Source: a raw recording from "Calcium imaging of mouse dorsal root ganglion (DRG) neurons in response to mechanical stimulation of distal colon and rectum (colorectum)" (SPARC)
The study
The authors image dorsal root ganglia (DRG, T12 to S1) still connected to the mouse colorectum ex vivo, to characterise how colorectal sensory neurons respond to mechanical and chemical stimuli and where those neurons lie.

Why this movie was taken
It is one of many recordings made to survey responses ganglion by ganglion, not chosen for what it shows. It films the S1 DRG of a female mouse, 20.1 weeks, zymosan group (treatment details not given). VGLUT2-Cre crossed with Ai95D makes VGLUT2 sensory neurons express GCaMP6f, brighter when calcium rises. Only a small share of the neurons serve the colon. The stimulus, read from the file name, is probably graded colorectal distension (15 to 60 mmHg); onset times are not recorded. Widefield, 175 frames over about 35 s (timed from this mouse's other recordings), one frame kept in 12, so brief events can be missed. Scale unknown. Top: fluorescence as deposited, reduced in size. Bottom: same field, aligned, each spot's rise over its baseline relative to its surroundings (black none, white 6%), lightly smoothed; whole-field changes are hidden, and focus shifts, movement or debris can light it up. Rings or crescents there during tissue shifts are probably dust on the optics.

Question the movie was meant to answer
Do any neurons in this ganglion change calcium during the recording, and if so which, when and how?

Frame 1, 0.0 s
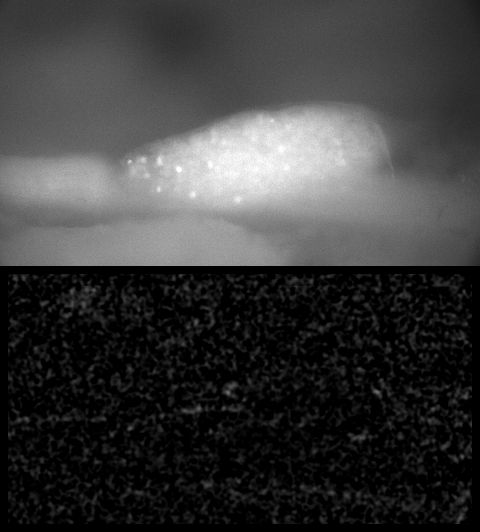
The S1 dorsal root ganglion holds the cell bodies of sensory neurons whose single axon splits, one branch running to the periphery, including the colorectum, and the other to the sacral spinal cord. When the gut wall stretches, mechanosensitive endings depolarise and fire; spikes that reach the soma open voltage-gated calcium channels, and GCaMP6f brightens within a fraction of a second, then fades more slowly as calcium is cleared. Graded distension, probably the stimulus here, should therefore pick out the few colon-innervating neurons, with low-threshold cells responding first. Zymosan is commonly used to inflame the colon and sensitise such afferents, but this animal's treatment is not specified.

Most of the ganglion appears to be at rest. Its neurons blend into a diffuse glow, since widefield light gathers signal from many layers of cells, while a scattering of distinct bright somata lies mostly at the tapered end, next to the adjoining nerve or root. Their steady brightness could reflect strong GCaMP expression, high resting calcium or poor health, so it does not by itself indicate firing. The rise-over-baseline map is mostly noise and thin dust-like streaks, but a small, soma-sized spot just inside the upper margin could be a neuron whose calcium is already raised. One frame cannot separate that from an optical mark.

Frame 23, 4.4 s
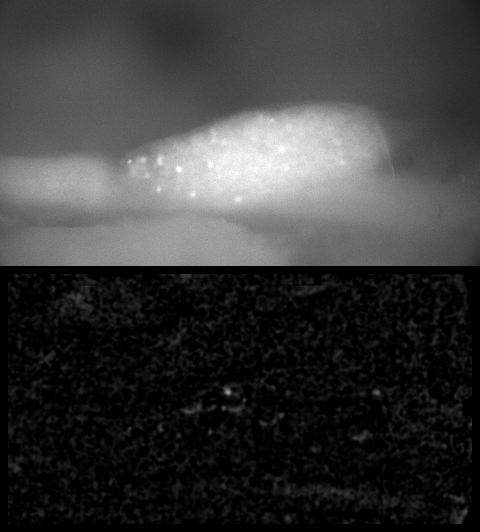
One S1 neuron, just inside the ganglion's upper margin, already has raised calcium before any clear stimulus. Its compact, soma-sized spot stays in place and fluctuates, dipping near 1.2 s and again at about 3.2 s and recovering within about half a second each time. The tissue hardly moves in these 4.4 s, and the dust-like crescents beside the spot keep their places, so movement against dust does not explain its changes. Ongoing, irregular firing is the likeliest reading, although its source is unknown: spontaneous activity, a resting load in the gut or a non-colonic input would all fit.

The bright somata at the tapered end hold steady brightness, which favours strong GCaMP expression or stably high resting calcium over changing spike activity, though steady firing cannot be excluded. The small mark at the blunt end's edge is weak and unsteady and is not convincing.

No other neuron changes. The colon may not yet be distended, or colon-innervating cells may be too few or too deep to resolve here, and isolated spikes could fall between the sampled frames.

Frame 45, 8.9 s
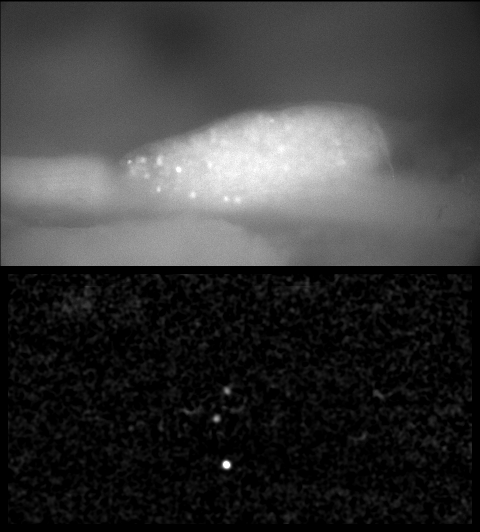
Two S1 neurons raise their calcium almost together. Both are quiet at 7.2 s, the stronger is climbing by 7.6 s, and both are clearly up by 8.0 s. The stronger, at the lower margin, appears as a new bright soma beside an already bright one; the weaker lies within the ganglion's glow, perhaps deeper, and shows clearly only in the rise-over-baseline map. The steady neighbour beside the stronger cell argues against a focus shift, and both signals are compact and soma-sized, unlike the dust-like crescents.

Such an abrupt rise fits spikes opening somatic calcium channels, and both cells are still elevated at 8.9 s, so they may be firing repeatedly or clearing calcium slowly after a short burst. The ganglion also shifts very slightly at 7.6 s, as if the attached tissue were tugged, so the common drive is probably the first colorectal distension, though no pressure trace confirms it. The weaker rise could mean fewer spikes, or a deeper soma diluted by out-of-focus glow.

The upper-margin neuron stays active, with a brief dip near 7.8 s before recovering by 8.4 s. It was firing beforehand, so it does not share this onset. Most neurons show no response, as expected if few serve the colon.

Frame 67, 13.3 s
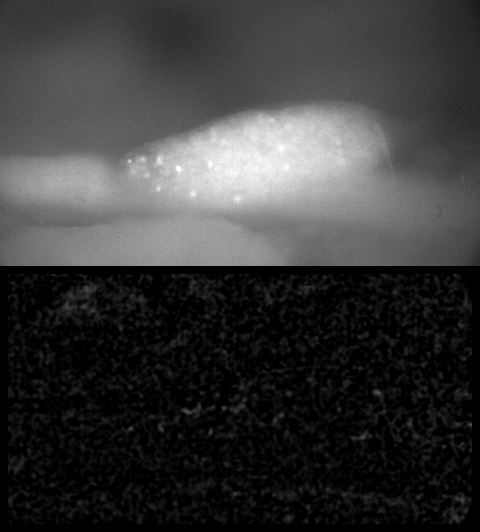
Both stimulus-locked neurons return to baseline within about a second of each other, ending a response that held for roughly four to five seconds. The lower-margin cell peaks near 9 s, fades by about a third by 11 to 12 s, then falls steeply from about 12 s and is nearly lost by 13.3 s, while its steady neighbour remains visible. The deeper cell likewise settles to a lower plateau, drops after 12.1 s and disappears.

A fading plateau followed by a steep fall favours continued firing that partly adapts and then stops, rather than slow clearance after one short burst. The ganglion relaxes slightly at about 12.3 s, matching the end of the response, so the drive was probably a distension step of about five seconds that was then released. In published work on this kind of preparation, distension was given as 5 s steps (PMC6513768).

The upper-margin neuron, active since the start, dims between about 9.2 and 10 s and falls silent by about 11 s, while the other two are still firing. Its silence begins midway through the step with no tissue shift, so it is a real loss of activity; inhibition is unlikely to be the only explanation, since its earlier firing was already irregular.

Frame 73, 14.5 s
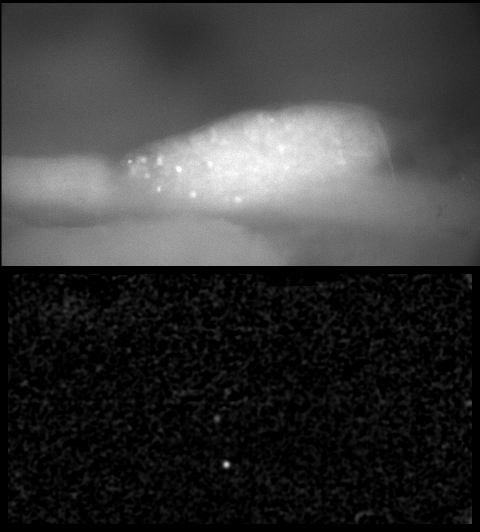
The same two S1 neurons begin a second calcium rise about a second after their first response ended, as the ganglion is pulled further than before. The lower-margin cell is at baseline through 13.9 s, clear by 14.3 s and still up at 14.5 s. The deeper cell rises in the same sampled frames, again more weakly. Both are compact, soma-sized and at their earlier positions, and the steady bright neighbour of the lower cell does not rise with it comparably.

The pull starts at about 13.9 to 14.1 s, some 6.5 s after the first slight shift, and the calcium follows within about 0.2 to 0.4 s. Repeated pairing with a larger displacement suggests a second, stronger distension step. The cells' prompt recovery argues against lasting adaptation as the reason for the earlier silence.

The upper-margin neuron, silent since about 11 s, also brightens at 14.3 to 14.5 s. The rise is small, but it sits exactly on that cell, so three neurons probably respond together to the start of this step.

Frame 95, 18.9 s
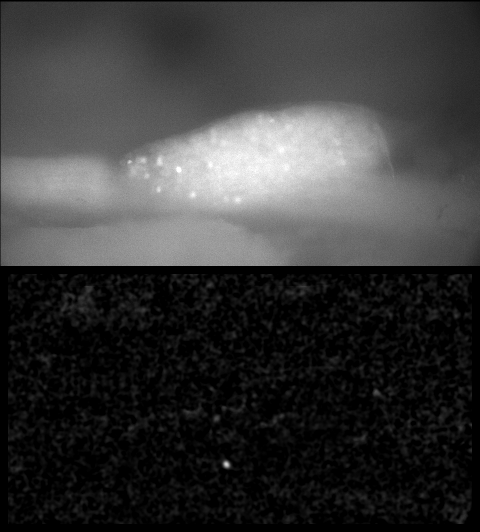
Both stimulus-locked S1 neurons complete a second calcium response, then rise again briefly as the pull on the ganglion is released. The lower-margin cell is strong by 14.9 s, starts to fall at about 17.3 s and drops steeply to 18.3 s without quite reaching baseline. The ganglion stays displaced until about 18.5 s, so the firing slackens roughly a second before the stimulus ends, as an adapting ending would. The deeper cell follows the same rise and fall.

The tissue springs back between 18.5 and 18.7 s, and the lower-margin cell brightens again at 18.7 s, the deeper cell by 18.9 s and more faintly. Timing at the release suggests an off-response: the colon wall recoiling, or fluid moving as it empties, could excite the endings, although the pressure itself is not recorded.

The displacement lasted about 4.5 s and began about 6.5 s after the first, which fits successive distension steps. Saturation of the rise-over-baseline map flattens the strong cell's peak there. The upper-margin neuron gives another brief, small rise at about 16.9 to 17.3 s, while the tissue is held, so it is again only intermittently active.

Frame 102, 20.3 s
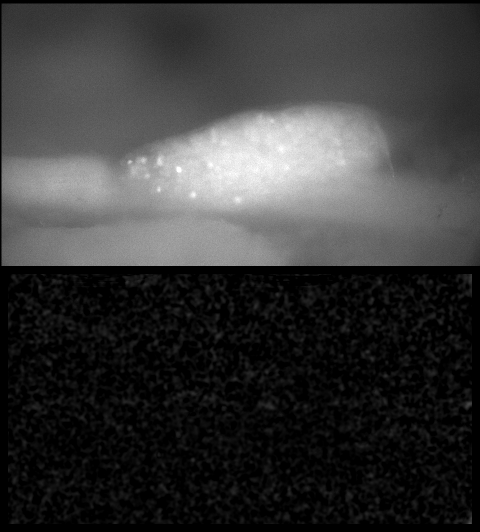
Both stimulus-locked S1 neurons finish a brief third calcium response, the one that began as the pull was released, and return to baseline. The lower-margin cell is already dimming at 19.1 s, weaker at 19.3 s, still faintly raised at 19.7 s and near baseline by 20.1 s, with its soma lost in the raw image while the steady neighbour remains. The deeper cell is clearest at about 19.1 s and then fades in parallel, so it joined this response too.

Calcium was raised for about 1.5 s, against four to five seconds the first time, so the drive was probably a short burst of spikes, quickly cleared. The tissue lay close to its resting position throughout, so this burst was not driven by a held stretch. An off-response to the end of the step fits better than a third distension or a shrinking series of responses.

The ganglion begins to move again at 20.3 s, in the same direction as in the earlier pulls, but no neuron rises in that frame, so movement alone does not reproduce these responses.

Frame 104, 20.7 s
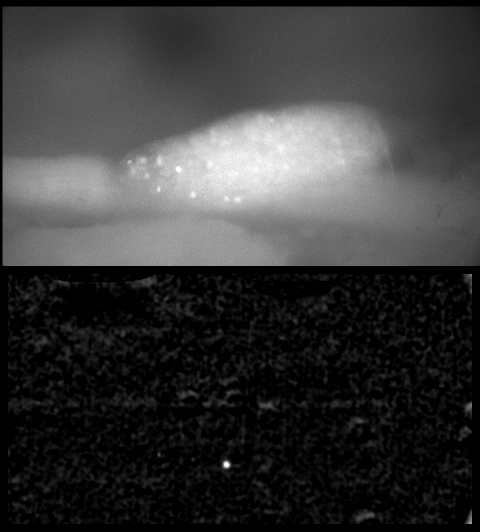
The lower-margin neuron fires again as the ganglion is pulled a third time, so it has not been silenced by lasting adaptation. The pull begins at 20.3 s and is larger by 20.5 s than either earlier one; the cell is at baseline at 20.3 s, brightening at 20.5 s and strong at 20.7 s, when its soma again stands out beside the steady neighbour. A climb over about 0.4 s fits a new burst of spikes adding calcium faster than it is removed.

The deeper cell shows no convincing rise yet. It may receive weaker drive or need longer, or its diluted signal may simply be below the noise. The upper-margin neuron is slightly brighter at 20.5 s, but for one frame only.

This pull starts about 6.3 s after the second, much as the second followed the first, and each has been larger. The sequence fits evenly timed distension steps of rising pressure, with the brief response before it belonging to the release. A small focus contribution cannot be fully excluded, but the steady neighbour brightens far less.

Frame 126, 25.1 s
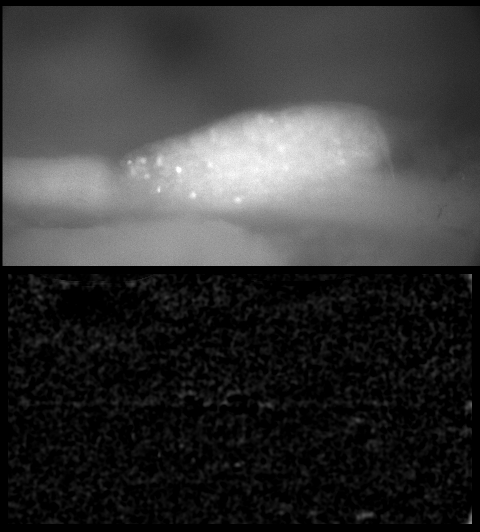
The lower-margin neuron completes another sustained response, and the deeper cell joins it late and briefly. The lower-margin signal stays strong through about 23.3 s, is clearly weaker by 23.7 s, faint at 24.3 to 24.5 s and almost gone at 25.1 s. Such a plateau fits repeated firing that keeps calcium entry ahead of removal, then slows or stops.

The deeper cell rises at about 21.3 s, peaks at 21.9 to 22.1 s and is back near baseline by 22.9 s, at its usual place and while the displacement is constant. It therefore lagged the pull by about a second and fired for about a second, whereas earlier it rose promptly with its partner. The two cells share the stimulus but not its time course, perhaps because the deeper cell's ending adapts or is loaded differently.

The ganglion stays displaced through 25.1 s, almost two seconds after the lower-margin cell began to dim. Calcium falling during a held displacement argues against focus shift and favours an adapting ending, unless pressure eased unseen. The upper-margin neuron flickers weakly, most clearly around 24 to 24.7 s, and a fainter spot nearer the tapered end at the same time is only a possible further responder.

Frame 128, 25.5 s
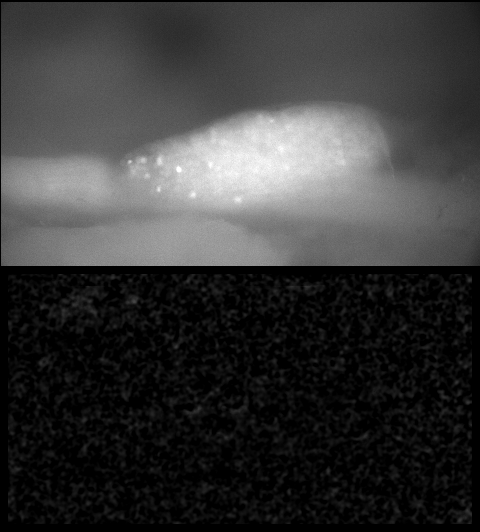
All the responding S1 neurons are near baseline as the third pull on the ganglion is released. Neither the lower-margin cell nor the deeper cell rises out of the noise, and the former's soma remains lost in the glow while its steady bright neighbour is still clearly visible. Calcium removal has therefore caught up with entry, meaning firing has probably stopped or become too sparse to detect.

The tissue springs back between 25.1 and 25.3 s, after about 4.8 s of displacement, which fits a held distension step that has just ended. Faint specks over some steadily bright somata fade with the return, as expected of slight misalignment rather than activity.

The previous release was followed within about 0.2 s by a burst in both cells; none appears here by 25.5 s. The off-response is therefore not obligatory. The lower-margin cell had already stopped responding well before this release, so its ending may have been adapted, although so brief an observation could miss a delayed burst.

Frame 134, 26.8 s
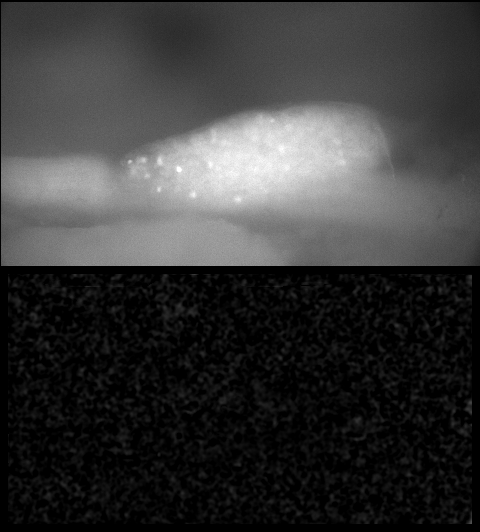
The stimulus-locked S1 neurons remain at calcium baseline through 26.8 s. Neither is detectable on the rise-over-baseline map, the lower-margin cell's soma stays lost beside its steadily bright neighbour, and the upper-margin neuron is quiet as well. The tissue has been close to its resting position since 25.3 s, so the silence fits a pause between distension steps: with no stretch, these endings do not fire detectably. Fatigue of the endings is still possible, although both cells recovered quickly after their first response.

The pause has lasted about 1.5 s since the release, close to the 1.6 to 1.7 s between the earlier releases and the next pull. The weak streaks in the ganglion stay nearly fixed through 26.6 s, then change together at 26.8 s, when the tissue begins a small new shift. A faint patch toward the blunt end appears with that change, but it is barely above noise and present only in this last frame, so it does not count as another responding neuron. If the shift reflects renewed traction, it has not yet been enough to excite any of the cells.

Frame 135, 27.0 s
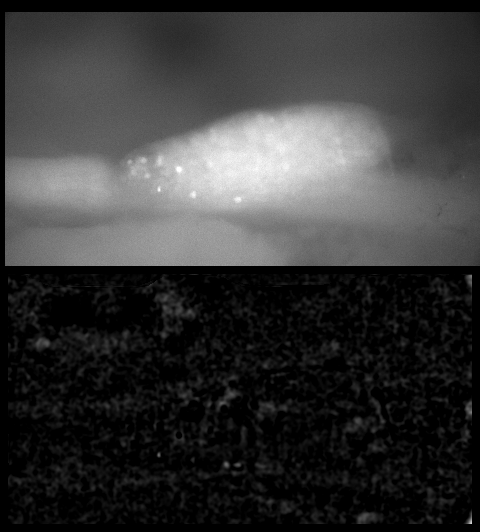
The whole S1 ganglion is displaced abruptly between 26.8 and 27.0 s, by more than in any earlier pull and by more than a soma's width. It comes about 6.5 s after the previous pull began, as the fourth and largest of a regular series, so a fourth and strongest distension step is the likely cause; published graded distension in this kind of preparation uses four steps, 15, 30, 45 and 60 mmHg (PMC6513768). Its focus changes too: somata in the thick middle blur into the glow, while a few near the lower margin look sharper.

A faint spot appears on the rise-over-baseline map at the lower-margin responder, but the responder's own soma has not brightened in the raw image, and the map blends neighbouring frames. Its steady neighbour and another bright soma toward the tapered end light up too, more than in earlier pulls. Focus and alignment therefore explain much of what shows at this instant, and renewed firing is not yet established. The deeper cell cannot be judged. A real response should grow as focus settles.

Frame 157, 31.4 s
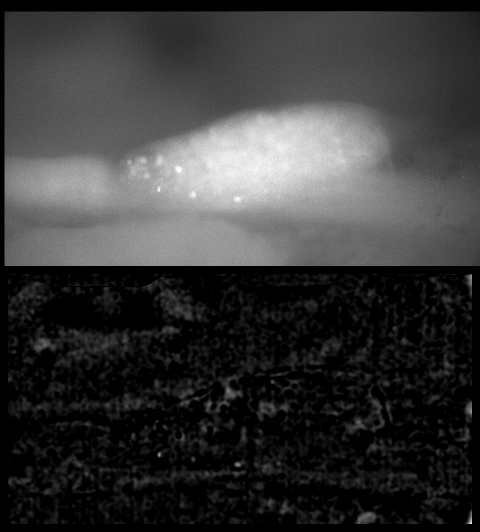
The lower-margin neuron fires again within about 0.2 s of the largest pull, and the deeper and upper-margin neurons follow later while the tissue is held. The lower-margin soma is absent at 27.0 s, stands out beside its steady neighbour by 27.2 s, begins to dim after about 28 s and is near baseline by about 30 s. It therefore stopped firing strongly after only about a second, sooner than in the earlier pulls, although the ganglion stays displaced throughout. That fits faster adaptation at the highest load, unless pressure eased unseen.

The deeper cell rises at about 29.2 s, peaks at 29.4 s and declines slowly until about 31 s, some two seconds behind the pull and as its partner fades. The upper-margin neuron is raised, unsteadily, from about 28.8 s through 31.4 s. Both signals are smaller and lie in a field disturbed by dust-like rings and altered focus, but each sits exactly on its cell and changes while the displacement is constant.

The three cells thus respond in turn rather than together, as if their endings differ in threshold, place in the gut wall or adaptation.

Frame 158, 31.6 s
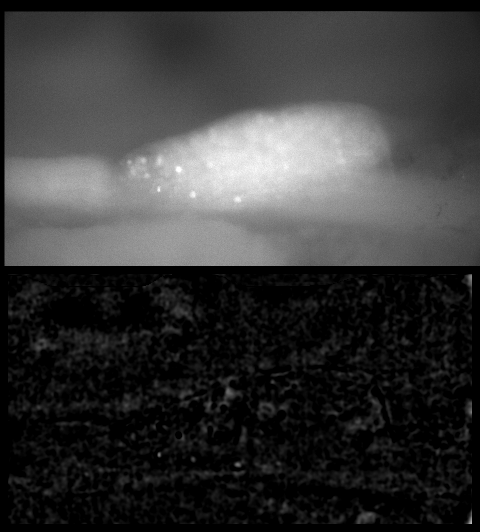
No S1 neuron changes its calcium abruptly over this 0.2 s. The lower-margin responder stays silent, more than a second after its last response was cleared, and the deeper cell's late response has sunk close to baseline. The upper-margin neuron is still mildly raised, so the ganglion is not entirely quiet.

Faint spots remain on several steadily bright somata near the lower margin, but they hold nearly the same strength. Another bright soma toward the tapered end appears as a dark core with a brighter edge, so altered focus or alignment explains these marks better than firing.

The ganglion remains as far displaced as before, some 4.5 s into the pull, while the strongest responder is quiet. Displacement alone does not keep that cell firing, which fits an adapting ending or eased colonic pressure, whereas the upper-margin neuron's continued activity shows that not every cell has fallen silent.

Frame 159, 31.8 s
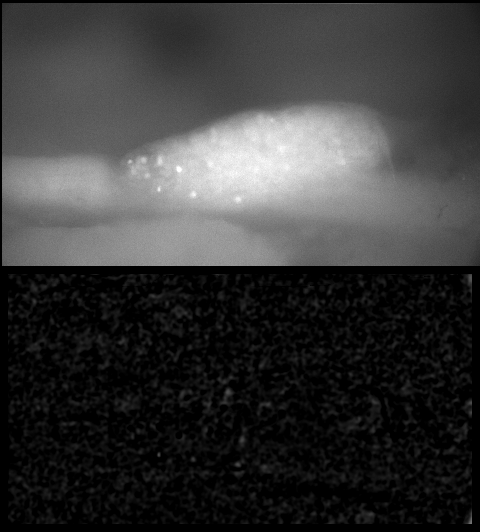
The S1 ganglion springs most of the way back toward its earlier position within 0.2 s, so whatever has pulled on the attached tissue since about 27 s has largely let go. The hold lasted about 4.8 s, like the earlier ones, which fits the end of a fourth distension step. Focus recovers with it: somata in the thick middle and the fine edge at the blunt end become distinct again.

No neuron visibly starts a new response to this release. The lower-margin responder stays at baseline, and the deeper cell shows no convincing rise, although its plane is now better focused. After the second pull both cells fired within about 0.2 s of letting go, so a prompt off-response should be appearing now, but one more sampled frame is needed to exclude it. The upper-margin neuron is still mildly raised, carrying over its activity from the hold.

The faint spots on the steadily bright somata weaken together as the ganglion moves back, which supports reading them as focus or alignment effects rather than firing.

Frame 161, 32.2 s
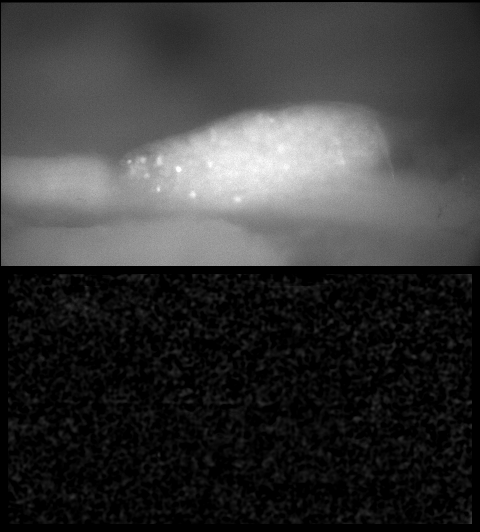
The S1 ganglion falls quiet as it settles. The upper-margin neuron, raised during the last pull, dims between 31.8 and 32.2 s and drops close to its silent level. The lower-margin responder is still silent, with no new soma beside its steady bright neighbour, and by 32.2 s the rise-over-baseline map is close to pure noise.

About 0.4 s has now passed since the recoil, and neither stimulus-locked cell has fired. After the second pull both rebounded within that time, while after the third neither did so promptly, so an off-response is possible in these cells but not reliable. It may need an ending that was still active shortly before release; the lower-margin cell had been quiet for more than a second this time. A delayed or weak response could still be missed.

The last specks on the steadily bright somata fade as the tissue returns to register, confirming them as alignment effects. With focus restored, the deeper cell's silence is more trustworthy than during the displacement.

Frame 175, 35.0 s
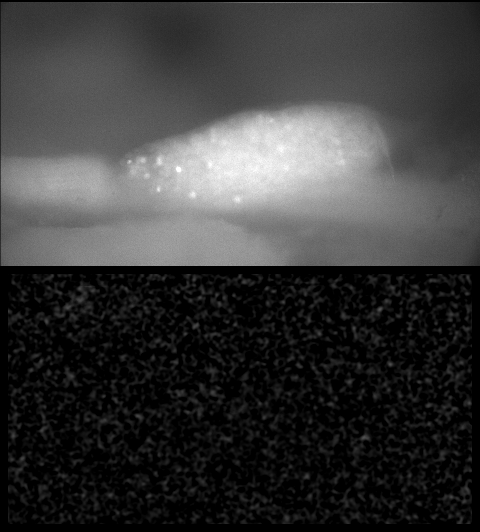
The S1 ganglion ends the recording quiet, with none of its three responding neurons raising calcium convincingly through 35.0 s. The lower-margin cell shows no new soma beside its steady neighbour, the deeper cell stays within the noise although focus has recovered, and the upper-margin cell remains near its silent level. The tissue stays near its resting position and no further pull comes, although earlier pauses lasted only about 1.6 s. The end of the distension series therefore explains the silence better than a brief gap, but lasting adaptation cannot be excluded without a new stimulus.

A faint spot near the lower blunt end recurs from 34.0 s, but it is barely above noise and has no matching new soma, so it is not a convincing responder.

Overall, the lower-margin neuron responded to all four pulls and once on release; the deeper neuron joined each of these, promptly at first and late in the last two pulls. The upper-margin neuron was active before any pull, fell silent during the first and returned intermittently. The first two behave like low-threshold distension-sensitive afferents, but without a pressure trace neither colonic origin nor threshold can be established here.

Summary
Sensory neurons in the S1 ganglion relay signals from peripheral tissues, including the colorectum, to the sacral cord. When their endings are excited, spikes reaching the soma let calcium in and GCaMP6f brightens; once firing stops, calcium is cleared and it dims.

The ganglion was pulled four times, each time further, at about 7.6–12.3, 14–18.6, 20.3–25.2 and 27.0–31.7 s. Such even, growing steps fit graded distension, which published work in this kind of preparation gives as four 5 s steps of 15 to 60 mmHg (PMC6513768). A lower-margin neuron fired at the start of every pull, but began to dim sooner in the later ones, and gave a brief extra response at the second release (18.7–20 s). A weaker, perhaps deeper neuron joined the first two pulls and that release promptly, then responded late and briefly in the third (21.3–22.9 s) and late in the fourth (29.2–31 s). A third neuron, just inside the upper margin, was already active at the start, fell silent between 9.2 and 11 s, flickered at 14.3–14.5 and 16.9–17.3 s and in the third pull, and was raised again at 28.8–32 s. All were quiet to 35.0 s.

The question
Yes: three neurons change calcium. Two respond to the probable distension steps, the lower-margin one strongly and the deeper one weakly; the third shows ongoing, fluctuating activity only loosely tied to them. The movie answers whether, which and when clearly, but how only partly. The best evidence is the onsets at 7.6 and 14.3 s, where compact somata brighten while steadily bright ones barely change, and the third neuron's loss of signal at 9–11 s, when the tissue hardly moves. The late responses of the weaker cells in the fourth pull are less secure because focus changed. Map saturation hides the strong cell's peak, and weak, deep or brief responses could be missed; one faint spot nearer the tapered end is only a possible responder. Without a pressure trace, neither colonic origin nor threshold is proven, but neurons at the same two places also respond in this mouse's mucosal shear recording and its other distension recording, which supports a colorectal input.

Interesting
1. The lower-margin neuron begins to dim about 4, 3, 3 and 1 s into successive pulls although the displacement is held, and fires again at only one release. Its ending probably adapts faster under higher load, though pressure may have eased unseen. Confidence is high for the timing, moderate for adaptation. Recording pressure and repeating the steps in reverse or at one constant level would separate load from repetition.

2. The deeper neuron responds promptly to the first two pulls but about one and two seconds late to the third and fourth. It may end in another part of the gut wall, or need slower creep of the wall to be excited. Confidence is moderate for the delay in the third pull, lower in the fourth. Local probing of the opened colon with retrograde tracing could test this.

3. The upper-margin neuron is active before any pull and falls silent midway through the first. It may be spontaneously active, sensitised by inflammation, or serve another target. Confidence is high that it changes, low for its cause. A longer recording without stimulation, then cutting or anaesthetising the nerve to the colon, would show where its activity arises. Persistently bright somata at the tapered end never respond convincingly.

